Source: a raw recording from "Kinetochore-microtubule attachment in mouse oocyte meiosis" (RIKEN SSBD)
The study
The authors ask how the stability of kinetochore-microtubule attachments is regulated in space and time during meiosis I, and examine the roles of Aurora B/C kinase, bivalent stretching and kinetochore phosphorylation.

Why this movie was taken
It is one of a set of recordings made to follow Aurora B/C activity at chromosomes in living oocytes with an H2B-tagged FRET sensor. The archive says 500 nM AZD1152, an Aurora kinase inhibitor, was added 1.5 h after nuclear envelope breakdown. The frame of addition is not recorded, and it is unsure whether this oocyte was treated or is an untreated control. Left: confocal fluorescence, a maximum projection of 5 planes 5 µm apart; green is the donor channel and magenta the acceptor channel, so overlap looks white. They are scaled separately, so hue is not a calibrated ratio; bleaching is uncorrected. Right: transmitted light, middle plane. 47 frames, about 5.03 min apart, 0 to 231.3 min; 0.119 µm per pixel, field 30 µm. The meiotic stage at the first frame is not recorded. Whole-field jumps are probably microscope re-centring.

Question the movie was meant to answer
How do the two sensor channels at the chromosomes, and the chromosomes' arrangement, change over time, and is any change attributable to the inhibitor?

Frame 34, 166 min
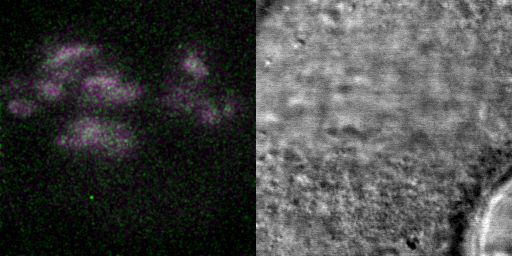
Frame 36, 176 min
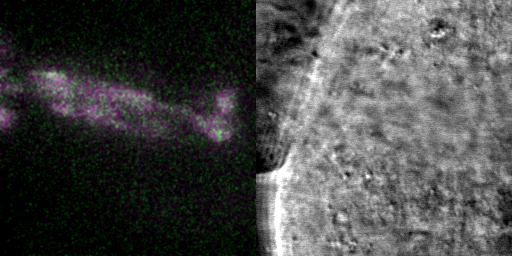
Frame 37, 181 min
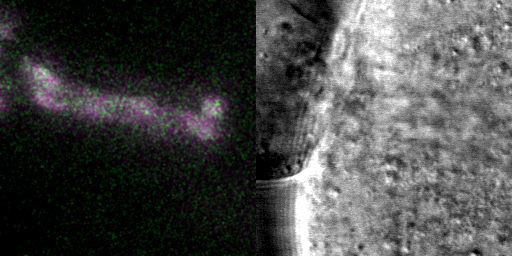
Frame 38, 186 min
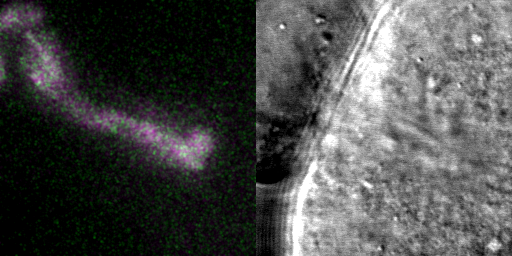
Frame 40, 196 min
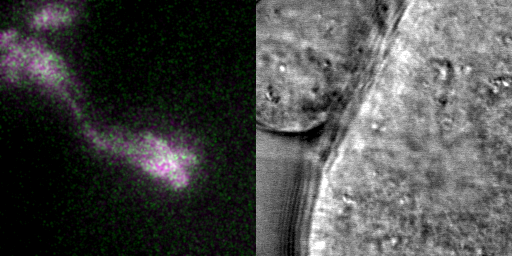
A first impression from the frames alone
Scattered bivalents collapse sideways into one thin strand within about 20 min, without first forming a plate. Seen: at 161 min separate masses span roughly 15 µm across the axis. By 171 min they are parallel bands within about 10 µm, and by 181 min one strand about 3-4 µm wide and 24 µm long. The dominant change is loss of width, while the chromatin lengthens along the axis. Known: normal anaphase I splits an equatorial plate into two compact groups. Inference: a broad spindle narrows into a tight bundle and gathers unaligned, stretched chromosomes, so chromosomes spread along the axis become a continuous bridge. The notes treat this mainly as lengthwise pulling; the simultaneous lateral squeeze may need a separate force such as microtubule bundling by midzone crosslinkers. Rotation of a flat array to edge-on view is the main alternative.

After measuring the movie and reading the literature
Scattered egg chromosomes narrow into one strand
In one mouse egg, chromosomes that were scattered just before division were drawn, in a flattened view, into one thin strand within about 20 minutes; two of three sister recordings narrow as clearly at division, which probably reflects the ordinary narrowing of a dividing spindle, although the spindle itself was not imaged.

First, what could not be tested. The movie is a flattened view of five planes 5 µm apart, with no labelled microtubules and unknown treatment. True width, spindle narrowing and the role of the inhibitor are therefore not established.

What is seen is clear in the main oocyte. Chromosomes scattered just before division stretch into parallel bands, converge and fuse. Between 161 and 176 min the projected RMS width falls from 4.1 to 1.65 µm while length grows; half-maximum width goes from 8.2 to 3.6 µm by 181 min. Before onset no frame was below 3.03 µm. The claim of no plate holds only just before onset: a ragged row is present at about 45-60 min and later disperses.

In the sister recordings the narrowing at division is clear in two of three, so three of four overall. L20 fails the strict test, since its later widths reach 3.17 µm against an earlier minimum of 2.94. L26 shows no clear lengthening, and L22 may begin as a ring-like plate seen obliquely. A single strand formed from an evidently scattered group is thus one of four.

Several measurements count against a simple squeeze. Width does not fall at every step, outer spans fall less than the bright core, the group later re-widens, an earlier narrowing was reversible, and captured intensity rises as width falls. The projection could therefore have produced part of the effect through tilt. It is unlikely to be all of it, because masses elongate and merge and the change coincides with division in three of four.

The cleavage furrow comes too late for the first narrowing but probably makes the final pinch at the cell border.

The likeliest reading, inferred, is ordinary anaphase acting on disordered chromosomes. In untreated mouse oocytes the spindle elongates and its midzone then narrows within about 25 min, before acute furrowing (PMC6168559). The match is imperfect: here width and length change together. The reader's separate midzone force is neither needed nor tested.

Aurora B/C inhibition could explain the disorder; AZD1152 is reported to cause misalignment and failed cytokinesis (PMC3937256). The main movie's display-scaled sensor ratio falls to about 0.55, but the other three are flat, so this stays open.

The source paper could not be read. Beyond PMC6168559, only the gathering of a scattered group into one strand, in one oocyte, is left as possibly new. That is a modest, largely ordinary result.

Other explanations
(1) Tilt or rotation of a flat array to edge-on view, as the main cause (about 18%). For: projection hides depth; fields re-centre and axes turn; L22 may start as an oblique ring; in-mask intensity rises as width falls; the main movie's earlier narrowing (frames 8-11) was reversible. Against: it would have to coincide with division in 3 of 4; in the main movie the masses elongate and merge rather than shift rigidly, and the RMS width stays at or below 2.21 µm from frame 37. It may contribute in all. (2) Cleavage-furrow squeezing (about 10%). For: the waist lies at the cell border from frame 38 and furrowing is obvious at 41-42. Against: narrowing begins at frames 33-35 away from a visible furrow and is uniform along most of the strand by 36-37. It likely explains the later pinch. (3) Threshold effects, or chromatin leaving the field (about 5%). For: edge contact from frame 36; mask noise. Against: half-maximum and RMS widths and images agree. (4) Lateral force specific to unaligned chromosomes (about 2%): nothing measured bears on it.

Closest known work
Nearest: PMC6168559 (opened): untreated mouse oocytes; anaphase I with spindle elongation, then midzone narrowing, before acute furrowing. Same: cell type, overall time course, narrowing, protrusion. Differs: tubulin labelled, aligned chromosomes forming clusters at the poles, elongation before narrowing. Left as new: only the appearance of a scattered chromosome group gathered into one strand, in 1 oocyte, by projection. PMC3937256 (opened in passages): AZD1152/ZM447439 or dominant-negative AURKC; misalignment, failed cytokinesis, polar body retraction. PMC13192740 (opened in passages): lagging and polar body retraction in juvenile mouse oocytes. PMC2082075: reduced Mad2 speeds anaphase I. PMC11461192: polar body extrusion despite misalignment. PMC8590096: permissive checkpoint. PMC12457643 and PMC4319955: opened, not close. PMC2995614: tried, not available.

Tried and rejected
Principal-axis percentile width is unstable before onset, because the cloud is nearly round and the axes swap; it is also low (10-12 µm) at about 40-55 min, during the ragged plate. Requiring every later frame to be narrower than every earlier one rejects L20. Sensor ratio as a treatment test: falls only in the main movie; flat traces cannot tell untreated, already inhibited or unresponsive sensor apart. The last search was refused because the quota was used. Not run: blind choice of onset, tilt correction, a control with a good plate.

